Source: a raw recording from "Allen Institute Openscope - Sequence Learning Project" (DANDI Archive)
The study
Head-fixed mice on a running wheel passively watch three 2 s natural movie clips (A, B, C) while two-photon microscopy images four visual cortical areas at two depths each. It asks whether cortical neurons come to predict a learned sequence, and whether this is common to several areas.

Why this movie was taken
It is one of many recordings, not chosen for its content, from a session with clips and grey screen in random order and no earlier A-B-C training on record. Awake male mouse 703100 (133 days; Cux2-CreERT2;Camk2a-tTA;Ai93), anteromedial visual cortex (AM), 265 µm deep, 24 min into the session. GCaMP6f in upper-layer excitatory neurons brightens when a cell fires. Left: fluorescence, fixed contrast. Right: same field as dF/F against each pixel's clip median, 0% black to +94% white; flickering speckle is noise. 142 frames, about 0.42 s apart, 0-59.26 s, each averaging 4 raw frames, so fast events are blurred; smoothed, motion-corrected, single plane; 1.2 µm per pixel. Onsets (s): A 22.8, 36.8, 38.8, 42.8, 44.8, 48.8, 58.8; B 0.8, 6.8, 12.8, 34.8, 50.8, 52.8; C -1.2, 10.8, 14.8, 18.8, 20.8, 24.8, 28.8, 30.8, 32.8, 46.8, 54.8, 56.8; grey 2.8, 4.8, 8.8, 16.8, 26.8, 40.8. Running: 3 s means of 8-32 cm/s.

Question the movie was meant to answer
Which cells, if any, change in brightness, when, and is there any relation to clips, grey screen or running?

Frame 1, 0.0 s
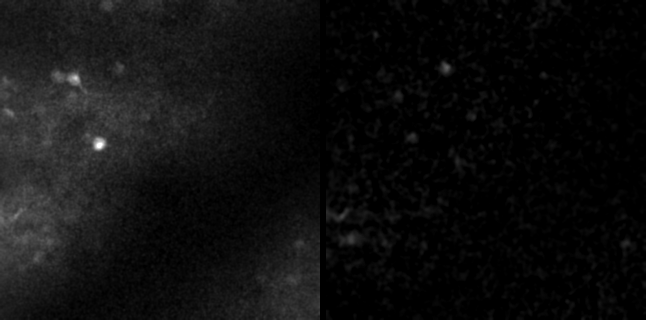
This is a thin optical slice through upper-layer excitatory neurons in AM, a higher visual area that receives input from primary visual cortex and elsewhere. When such a neuron spikes, calcium enters through voltage-gated channels and binds GCaMP6f. The brightening rises quickly and fades over hundreds of milliseconds, so each frame reports recent firing rather than single spikes. In other studies, running and arousal also alter activity in mouse visual cortex, so clip responses must be separated from behavioural state. Without recorded training, the clips test sensory or spontaneous activity more than a learned prediction.

About 1.2 s into clip C, the population is mostly quiet, with sparse, weak activity. A dim soma in the upper field stands modestly above its median, as does a faint cell beside the brightest soma. That brightest soma itself shows little dF/F, so its brightness is close to its own baseline and may reflect strong indicator expression or sustained calcium. Near the lower-left edge, a bent neurite and a diffuse patch, perhaps neuropil or an out-of-focus cell, are slightly elevated. The broad dark diagonal band is probably the shadow of an overlying vessel, so silence there is uninformative. One frame cannot link any of these signals to the clip.

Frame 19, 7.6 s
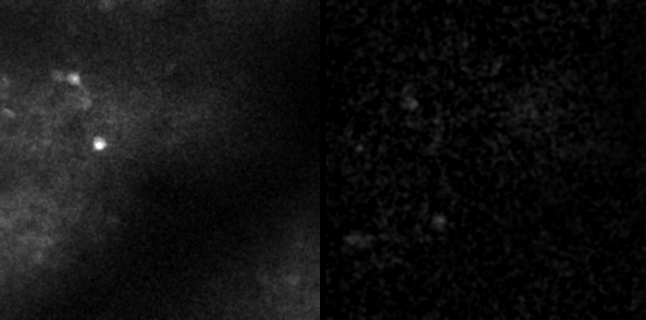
Different neurons take turns firing in brief bouts, and the population never activates together. The upper soma seen at the start peaks at 0.4 s, late in C, and decays through B. A soma near the lower-right edge, faint late in C, is bright from 1.3 s in B and nearly back to baseline by 3.8 s in grey. It is silent 0.8 s into the next B, so this B did not evoke the same early response. A second upper soma peaks at 2.1 s and fades similarly. A different lower-right soma, about 60 µm from the first, bursts just as strongly at 5.5 s, 0.7 s into the second grey.

The cell just below the bright soma with a neurite is a weak B candidate, modestly raised by 2.5 s and again now, alongside a faint soma near the lower centre. In contrast, a lower-left soma is raised throughout both greys with a diffuse halo, probably neuropil or out-of-focus processes, and a broad haze appears on the right by 6.7 s, before B. Activity therefore does not require a clip. Recurrent input or behavioural state could drive it, but coarse running averages cannot separate these. The brightest soma stays at its baseline.

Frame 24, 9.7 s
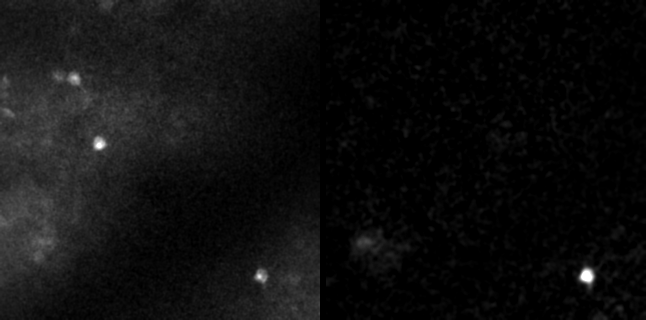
As clip B gives way to grey at 8.8 s, activity passes from one set of neurons to another. The cell below the bright soma with a neurite stays modestly raised until the end of B, then drops to near baseline by 9.2 s. Raised at a similar phase in two B presentations, it is a stronger B candidate, though still weak. A faint soma near the lower centre fades by 8.4 s, still during B.

The second lower-right soma is at baseline at 8.8 s, bright by 9.2 s and at the top of the dF/F scale by 9.7 s, suggesting a sustained burst that keeps adding calcium. It is the cell that burst early in the previous grey, not the one that fired in the first B, so it becomes a grey candidate. Because that earlier burst followed another grey rather than a clip, a simple clip-offset response is less likely than grey-related or spontaneous firing.

The lower-left soma and its diffuse surround rise again in grey, as earlier, making them a grey or clip-offset candidate. The surround is probably neuropil. A global running effect seems unlikely, since one cell quiets as others rise.

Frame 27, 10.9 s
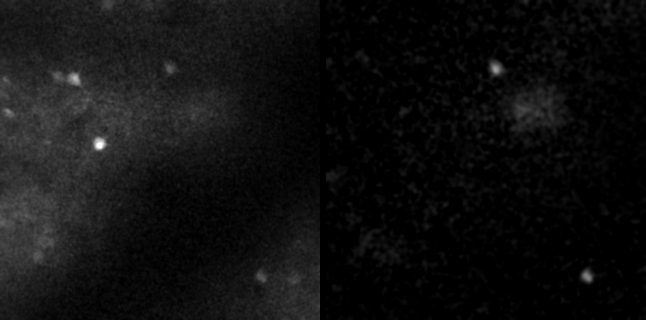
A new group becomes active late in grey as the earlier one winds down. The second lower-right soma stops its strong burst: its dF/F falls from the top of the scale at 9.7 s to a modest level by 10.9 s. Calcium is probably being pumped out faster than new spikes admit it, with a few late spikes perhaps slowing the decline. The lower-left soma and its surround also fade, starting before the clip changes, so C did not switch them off.

The upper soma that peaked during the first B is silent at 10.1 s, clearly raised by 10.5 s and still raised at 10.9 s, so it needs no B to fire. The broad haze below it, first seen at the end of the previous grey, returns at 10.5 s and strengthens by 10.9 s. About 50 µm across without a sharp body, it is probably neuropil or an out-of-focus neuron. Both rises begin before C starts at 10.8 s, so C cannot easily explain their onset. The haze's second late-grey appearance suggests a delayed grey response, although spontaneous or state-linked input remains possible; the random order makes anticipation a weak explanation.

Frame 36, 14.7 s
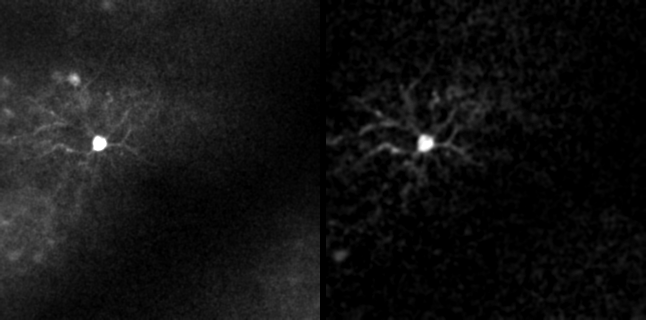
The brightest neuron suddenly fires hard, probably in a high-frequency burst. It stays near baseline through 14.3 s, but by 14.7 s its soma reaches the top of the dF/F scale and its branching dendrites light up. Back-propagating spikes, perhaps with local dendritic spikes, probably open calcium channels along the branches. Nearby somata do not brighten with it, which argues against tissue movement or global arousal. The burst comes about 1.9 s into B, just before the switch to C, yet the two earlier Bs showed no comparable surge, so one event does not make it a B response.

Before this, activity again passed between cells. During C, the late-grey upper soma, its haze and the lower-right soma faded, while a soma just right of the brightest cell fired at 11.3-11.8 s and the upper soma of the opening frame at 12.6 s. The latter was also active late in the first C, making it a C candidate. Early in B the faint lower-centre soma rose briefly at 13.4 s, as in the previous B. The weak B candidate then rose modestly in its third B, which strengthens its case, and a lower-left edge soma peaked at 13.9 s.

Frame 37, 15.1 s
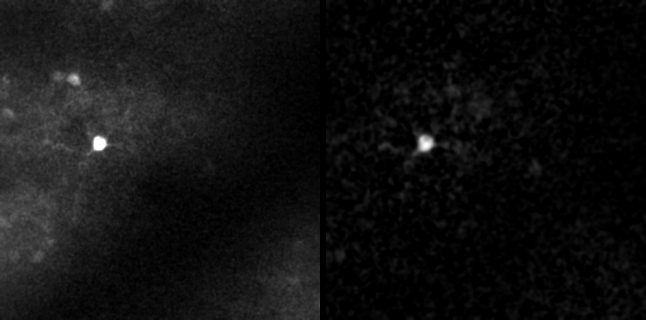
The brightest neuron's burst has ended or slowed sharply, and its calcium is clearing. By 15.1 s most of the dendritic tree has sunk into the noise, leaving short stumps near the soma and part of one branch toward the left. The soma is still strongly raised, though slightly dimmer. Thin dendrites have much membrane for their volume, so pumps and exchangers probably clear their calcium faster than the bulky soma's. The difference may be exaggerated, because the soma reached the top of the scale at 14.7 s, hiding its true peak, while the dendrites started lower. Rapid loss across many branches argues against sustained firing, though a few somatic spikes could continue.

C began only about 0.3 s ago, after the burst was visible, so it did not trigger it; whether the switch helped end it is unclear. The lower-left edge soma also fades. A faint patch at the margin of the dark band may be another soma, but it is barely above noise.

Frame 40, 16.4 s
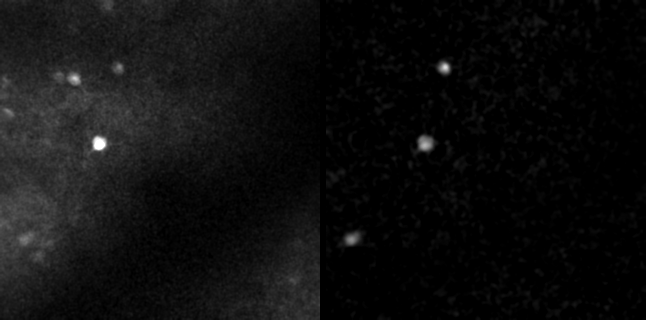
Two more neurons join in partway through clip C, while the brightest cell stays active at a lower level. The upper soma, to the right of the bright pair, rises clearly by 15.6 s, about 0.8 s into C, and climbs through 16.4 s, so it is probably still spiking faster than its calcium clears. A lower-left soma follows, faint at 16.0 s and clear by 16.4 s. Their staggered starts suggest separate inputs, perhaps different moments of the clip, rather than one shared arousal signal. The upper soma also fired late in the two previous Cs, peaking 1.6-1.8 s after onset each time as now, and has stayed quiet in B and grey apart from decaying calcium, so three Cs in a row make it a good C candidate. The lower-left soma lies about 15 µm from the earlier grey candidate and is a different cell, so its rise does not weaken that label.

The brightest soma drops by 15.6 s, then barely changes through 16.4 s, while its dendrites stay in the noise. GCaMP6f usually decays faster than that, so low-rate spiking probably continues, although heavy indicator expression could buffer calcium and prolong the signal.

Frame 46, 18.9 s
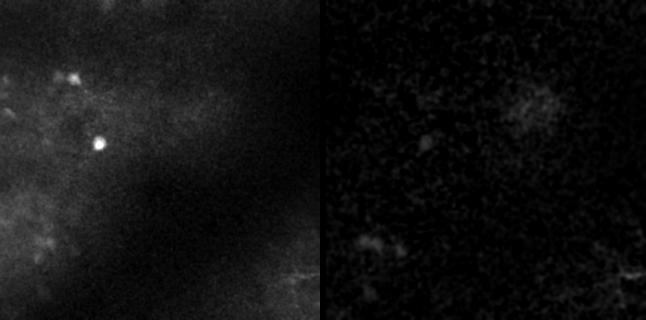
The C-period cells wind down as grey begins at 16.8 s, and weaker, more diffuse activity builds elsewhere. The upper C candidate dims after 16.4 s and is nearly at baseline by 18.5 s, consistent with input ending around clip offset. The lower-left soma fades by 17.7 s, but the neighbouring grey candidate and its surround then rise, and several other lower-left somata brighten unevenly from 17.2 s. This is the fourth grey with activity in this group, which strengthens its association with grey.

The broad haze toward the right, well above the dark band, reappears by 18.1 s and persists at 18.9 s. This is its third late-grey appearance; one preceded B and two preceded C, so the next clip does not explain it. Near the lower-right edge, a thin neurite lights up at 18.9 s, too close to C onset to assign.

The brightest soma drops again at 16.8 s and then declines smoothly without rebounding. The earlier flat stretch still suggests some spiking, whereas this slower fade fits buffered calcium clearance.

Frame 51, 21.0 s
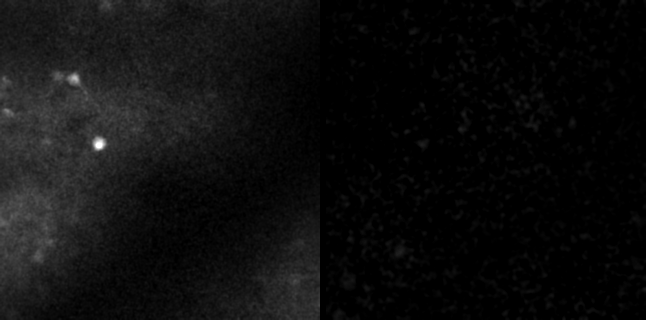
Activity passes through a staggered series of cells during clip C, then nearly all of it subsides. The lower-right neurite, already active at C onset, peaks with side branches by 19.3 s, stays bright at 19.8 s and is almost gone by 20.2 s. Its sharp branching suggests dendritic calcium from spiking or strong local input, although its soma is not identifiable. One lower-left soma climbs alongside it, then fades gradually.

About 1 s into C, two other somata appear, one right of the brightest cell and one at the edge of the haze; another lower-left soma follows by 20.2 s. The soma right of the brightest cell also fired 0.5-1 s into the C at 10.8 s, though not in the C at 14.8 s, making it a second C candidate. These offsets could reflect different moments of the clip or recurrent spread. Some lower-left cells are thus active in C as well as grey.

By 21.0 s, 0.2 s into the repeated C, the population is almost quiet. The haze has mostly faded, and the brightest soma is near baseline without rebounding, supporting slow calcium clearance. This repeat will test whether the same order recurs.

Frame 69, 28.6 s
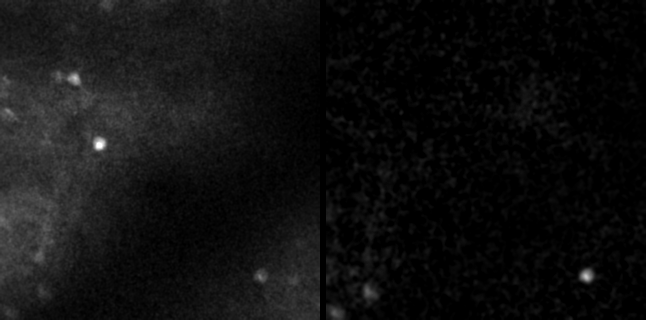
Individual neurons keep firing in separate bouts, and one lower-right neuron again fires hard in grey. In the repeated C, only the soma right of the brightest cell returns, weakly at 21.4 s, so the earlier order does not recur. The first lower-right edge soma, silent at 22.7 s, nears the top of the dF/F scale by 23.5 s, about 0.7 s into the first A, then is weak by 24.8 s. Because the same cell fired in the first B, it is not selective for A. A small soma beside the brightest cell rises from 24.0 s, peaks at 24.4 s within A and fades into C.

The upper C candidate fires again, peaking at 25.6 s in C, after little response in the previous two Cs; it favours C but is unreliable. The second lower-right soma bursts moderately at 25.2 s, early in C, and fades by 26.9 s. It then surges near the top of the scale at 27.7-28.2 s, about 1 s into grey, its third strong burst in grey, although the C bout means grey is not required.

Two lower-left somata are raised by 28.6 s, one from 27.7 s, and the right-hand haze returns faintly at 27.7 s. This supports a grey association, although arousal or recurrent input could also explain it.

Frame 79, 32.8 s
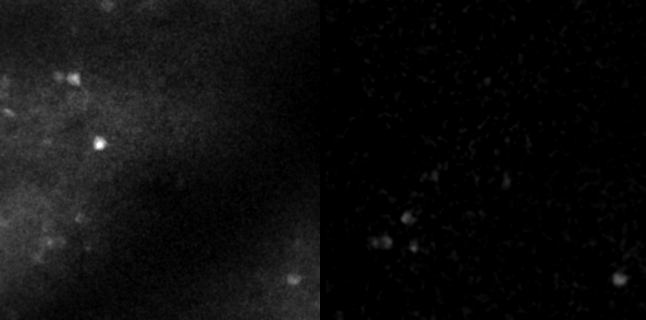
Consecutive C clips test repeatability, and one neuron answers both, strongly and then weakly. The soma to the right of the brightest cell is raised by 29.4 s, peaks at 29.8 s, about 1 s into C, and is back near baseline by 30.7 s, a compact burst. It fired at a similar moment in the Cs at 10.8 and 18.8 s and has not fired in other conditions, so it is the best C candidate so far. In the repeat it rises only faintly, at 31.5-32.4 s. Adaptation or a varying brain state could explain the weaker response.

The late-grey lower-right soma fades within about a second of C onset, whereas two lower-left somata stay raised until at least 29.8 s, so C did not simply silence the grey group.

During the second C, a separate lower-left cluster builds. One soma rises from 31.5 s and peaks at 32.4 s, 1.6 s into the clip; it is the cell that fired 1.4 s into C at 20.2 s, so it too may favour C. Others join by 32.8 s as a lower-right edge soma brightens. These begin before the third C, so that clip did not recruit them.

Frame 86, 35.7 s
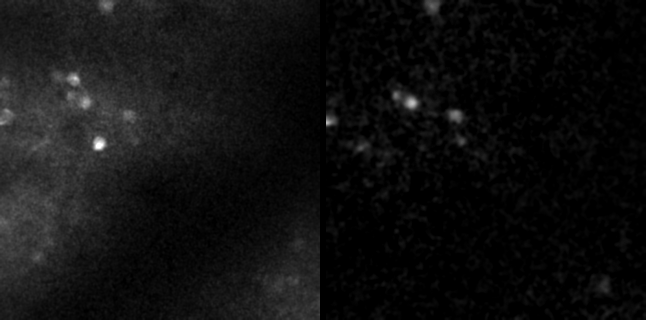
Clip C gives way to B, and active neurons shift from a scattered few to a compact upper group. The lower-right edge soma drops sharply by 33.2 s, and most of the lower-left cluster with it, just after the third C begins. One lower-left soma then rebounds, peaks near 34.0 s and fades by 35.3 s, so it probably received fresh input during C. At 33.6 s, about 0.8 s into C, the soma right of the brightest cell and the upper C candidate fire briefly. The first has now responded, at varying strength, in three Cs running, which strengthens its C preference.

A small soma between the bright soma with a neurite and the B candidate rises by 34.9 s, perhaps too early for B to be its sole cause. The B candidate itself follows at 35.3 s and is far stronger by 35.7 s, about 0.9 s into the clip, alongside a left-edge soma and a soma right of the pair; a top-edge soma is up from 34.9 s. This is the candidate's fourth B in a row and its largest response yet, a strong case for B selectivity. Lower-left quieting argues against uniform arousal; shared visual or recurrent input is likelier.

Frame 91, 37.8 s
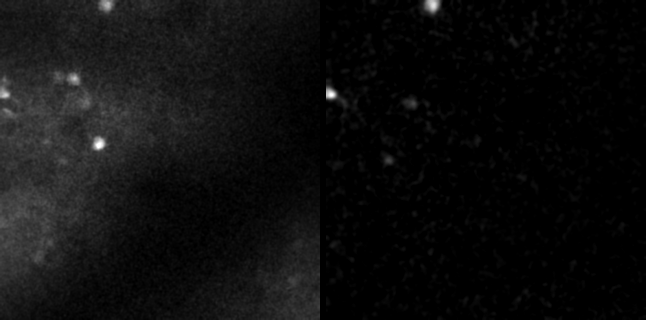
Clip B gives way to A, and the late-B group winds down while another neuron fires hard. The B candidate climbs to a peak of about 80% dF/F at 36.6 s, near the end of B, then dims steadily to a faint trace by 37.8 s, as if spiking slowed near clip offset. It has now risen in all four Bs and in no other condition, and this response is more than three times its earlier ones. Its smaller neighbour falls from 36.1 s. The top-edge soma reaches the top of the scale at 36.6-37.0 s and fades more slowly, probably from a larger calcium load or some continued spiking.

A small soma near the dark band's margin, right of the brightest cell, flashes at 37.0 s but is already faint at 36.6 s, so A did not start it. A second left-edge soma, distinct from the one active in B, rises by 37.4 s and surges by 37.8 s, 1 s into A. It is a new A candidate, testable in the coming repeat. The lower-right edge soma that fired in the first A stays silent at its former response time, weakening any A preference.

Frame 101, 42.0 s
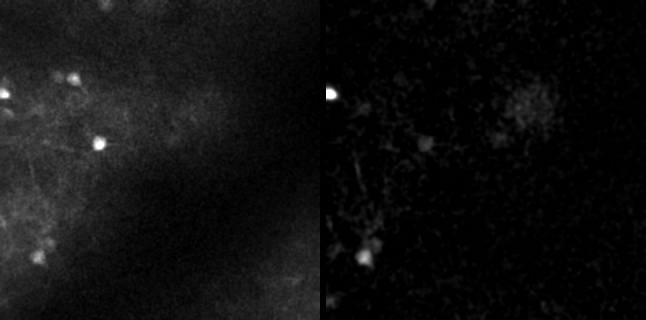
The repeated A fails to reproduce the left-edge soma's earlier response, and the switch to grey brings back a familiar group. That soma fades through 39.5 s and stays weak about 1.1 s into the second A, the point at which it surged in the first. It then fires hard again between 40.3 and 40.8 s, around clip offset, and is at the top of the scale in grey, so a simple A preference is less likely.

The rest of the population is nearly silent during A. About 0.4 s into grey one lower-left soma brightens; by 42.0 s it dims as its neighbour becomes stronger, and a neurite above them lights up. The right-hand haze returns by 41.2-41.6 s. It has now appeared in five of six greys, missing only the first, after clips B, C and A and after another grey. This strengthens a grey-related input to local neuropil over a response to the end of any one clip, although arousal remains possible. The brightest soma rises only modestly, with some dendrites visible, suggesting a few spikes. The top-edge soma's slow fade fits prolonged clearance, perhaps with sparse spiking.

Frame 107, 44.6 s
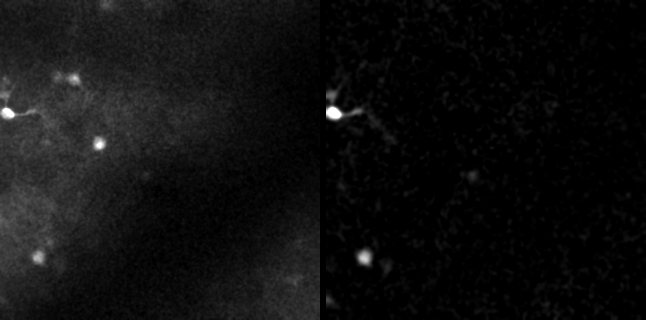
Late grey ends with a strong burst from one lower-left neuron, the soma already raised at 42.0 s. By 42.4 s it saturates and a fan of dendrites lights up, probably through back-propagating spikes. The dendrites persist at 42.9 s but are mostly lost in noise by 43.3 s, while the soma dims only slowly, the same compartment difference seen in the brightest cell. The burst began before A at 42.8 s, but this cell was quiet or barely raised in earlier greys, so it adds to the lower-left group rather than repeating one cell's habit. The haze is already weakening at 42.4 s, and the brightest soma peaks only modestly then before fading, so these signals do not move as one.

During A, a small soma at the dark band's margin appears at 42.9 s, peaks at 43.7 s and fades. It lies about 40 µm from the cell that flashed near A onset at 37.0 s, so it is a new A candidate from one trial. The left-edge soma keeps declining 1 s into A, further weakening its A preference. Its lower neighbour, near baseline at 44.1 s, bursts by 44.6 s with a lit dendrite, before the next A starts.

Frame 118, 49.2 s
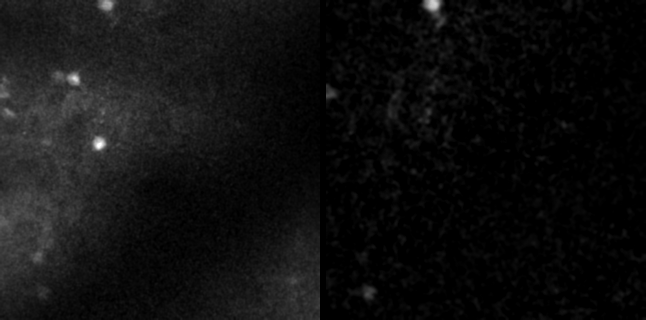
During A, a small left-side group fires together, then gives way to other cells around the switch to C. By 45.0-45.4 s, the upper left-edge soma and a small soma left of the brightest cell near the top of the scale. The upper left-edge soma stays there until 46.2 s, so it probably keeps spiking for over a second. The lower left-edge soma falls to half scale by 45.8 s from its pre-A burst, then rises again to 46.7 s, a second burst late in A. All three then decay, faint or lost by 48.3 s. The upper left-edge soma, the former A candidate, fires in some A clips, at varying times. The dark-band soma peaks again at 45.8 s, 1.0 s into A, matching its 0.9 s peak in the previous A, so it becomes a better A candidate.

By 47.1 s, 0.3 s into C, the bright soma with a neurite fires, lighting its dendrite, as does a lower-right soma. A cell below it rises late in C; it lies about 25-30 µm from the B candidate, which stays silent. The top-edge soma, quiet at 48.3 s, starts by 48.8 s and is strong by 49.2 s, early in A, so its earlier activity in B was not exclusive.

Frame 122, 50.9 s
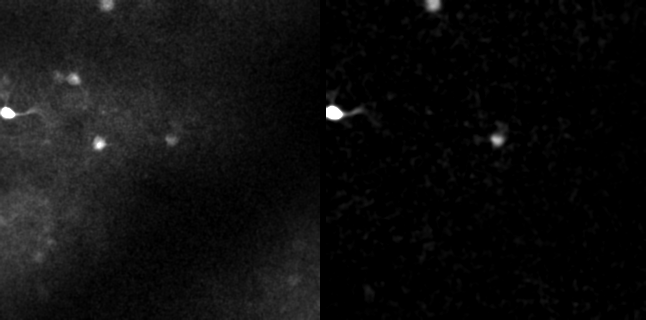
The lower left-edge neuron fires a prolonged burst during A. Near baseline at 49.2 s, it surges by 49.6 s, 0.8 s into the clip, and stays at the top of the dF/F scale, with its dendrite lit, through 50.9 s. The brightest cell's dendrites dimmed within one frame after its burst, so this lasting dendritic signal suggests continued spiking rather than slow clearance alone. The same cell burst just before the previous A and again late in it, so its activity clusters around A without being locked to one moment of the clip. Its upper neighbour stays weak, which again makes that cell an unreliable A responder.

Two somata right of the brightest cell fire in turn. One, the cell that flashed at 37.0 s, is modestly raised at 49.6-50.0 s and gone by 50.4 s, when a second, farther right, appears and strengthens by 50.9 s. This rise precedes B at 50.8 s, so B did not start it. Both are distinct from the C candidate, which lies closer to the brightest cell and stays silent here. The top-edge soma sags until 50.4 s and then turns upward, while a lower-left soma fades, arguing against general arousal.

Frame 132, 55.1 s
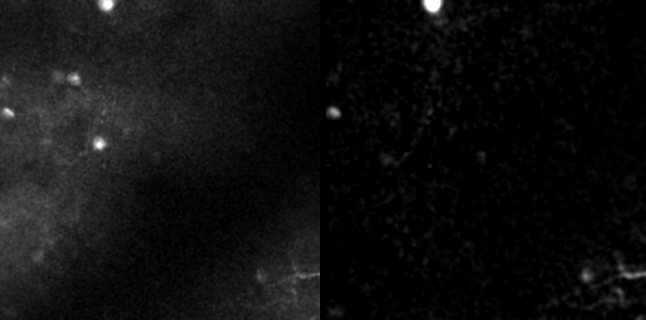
Two back-to-back B clips show that many responses fail to repeat, but one weak cell does. In the first B, the far-right soma stays active and its left neighbour joins by 51.7 s. Both are gone by 53.0 s and do not return in the second B, so their firing was probably recurrent or state-linked. In contrast, the faint soma near the lower centre peaks 0.9-1.0 s into both clips and then fades. It was also active 0.6-0.8 s into the Bs at 6.8 and 12.8 s and in no other condition, making it a small but consistent B responder. The main B candidate misses the first B but rises modestly 0.6-1.0 s into the second, its fifth response in six Bs.

The left-edge neuron's calcium clears, dendrite first, then rebounds strongly at 54.2-54.6 s, indicating renewed spiking. The top-edge soma, which reached the top of the scale at 51.3 s and sagged through 54.2 s, surges again from 54.6 s. The lower-right neurite and a soma beside it, the one that burst in grey, also begin at 54.6 s and strengthen by 55.1 s. These rises precede C at 54.8 s, so C did not start them.

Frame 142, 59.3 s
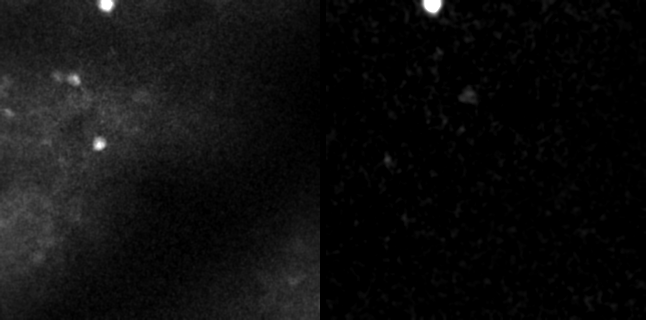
A small group of neurons answers two back-to-back C clips at nearly the same moment. The soma right of the brightest cell is raised 0.7-1.1 s into the first C, back to baseline by 56.7 s, and then surges 0.8 s into the second to about 80% dF/F, its strongest response. A small soma to the brightest cell's left and a lower-left soma rise with it in both clips, and all fade by early A. Such timing fits input locked to a particular part of the clip. The right-hand cell has now responded in eight of eleven complete Cs and never in A, B or grey, since the cells that fired nearby in A and B are separate neighbours. It is a convincing though variable C responder.

Two other lower-left somata respond mainly to the first C, and the lower-right neurite fades by 56.3 s. The top-edge soma stays saturated through both Cs into A, with a faint beaded process, probably its dendrite, at 57.2 s, suggesting continued spiking. Another soma above the right-hand cell fires at 58.8 s, at C offset. Overall, sparse bouts vary between trials; coarse running averages cannot settle the influence of running.

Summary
These upper-layer excitatory neurons in AM fire in sparse, staggered bouts. Spiking opens calcium channels and GCaMP6f reports the calcium until it is buffered and cleared. At most about six of some three dozen active sites were strongly raised at once, and no population-wide activation was visible. Early on, lower-right and lower-left somata took turns, some in grey (1.3-10.9 s). At 14.7 s the brightest neuron fired one strong burst that lit its dendrites; they were largely lost within a frame or two, while its soma declined over seconds. A diffuse neuropil-like haze rose in five of six greys, and one lower-right soma burst in three (5.5, 9.7, 27.7 s). A lower-left neuron burst at 42.4 s. The lower left-edge neuron burst at 44.6 and 46.7 s and from 49.6 s, all during A, and the top-edge neuron stayed saturated from about 55 to 59.3 s across C and into A. A few small cells followed the clips consistently. Clip input, recurrent activity and behavioural state probably combine to set which cells fire.

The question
The movie answers partly. Most bouts, including the largest, have no clear link to the stimulus, but a few signals do. The cell below the bright soma with a neurite rose in five of six Bs, missing the one at 50.8 s, and a faint lower-centre soma in four, each with no response to A, C or grey. A soma just right of the brightest cell responded, usually 0.6-1.0 s after onset, in eight of eleven complete Cs and never otherwise; an upper soma fired in five Cs only. Such coincidences would be rare if clip order were shuffled, although one minute gives few trials. The right-hand haze, about 50 µm wide, preferred grey, as did a lower-left soma and its surround in the first four greys. A lower-right soma favoured grey but also fired in C. A preferences are weaker: a dark-band soma peaked about 1 s into two As, and left-edge bursts clustered around A at varying times. Absence of signal is not silence, since about 40% of single spikes were detected in this mouse line even in close-up recordings (PMC8060029). Running shows no clear relation: against the 3 s means, the number of active cells tends to fall with speed while total dF/F tends to rise, both weakly. Elsewhere, the sign of running modulation differs among visual areas and is negative in anterior ones (PMC8967903).

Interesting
1. Calcium left dendrites sooner than somata after the bursts at 14.7, 42.4 and 50.9 s. Thin branches probably clear calcium faster, although dim dendrites also reach the noise earlier and saturated somata hide their own early decline. Confidence is moderate. Faster imaging with simultaneous patch recording, fitting decay in each compartment after known spike counts, would test it.

2. The right-hand haze appeared 0.4-1.9 s into five greys, four following clips (B, C or A) and one following another grey. This suggests grey-driven or released input to neuropil rather than memory of one clip. It was weak or absent in the first grey. Confidence is moderate for the grey preference and low for the cause, because an out-of-focus neuron or arousal could produce it. Imaging several planes, labelling incoming axons, varying grey duration and tracking pupil size would distinguish these.

3. Burst durations differed greatly: the brightest neuron's surge was brief, whereas the left-edge dendrite stayed lit for over a second and the top-edge soma stayed saturated for about 4 s. This could reflect persistent recurrent drive or different intrinsic excitability, but indicator buffering and display saturation are alternatives. Confidence is low. Unsaturated imaging, voltage imaging or cell-attached recording would show whether spiking really persists.

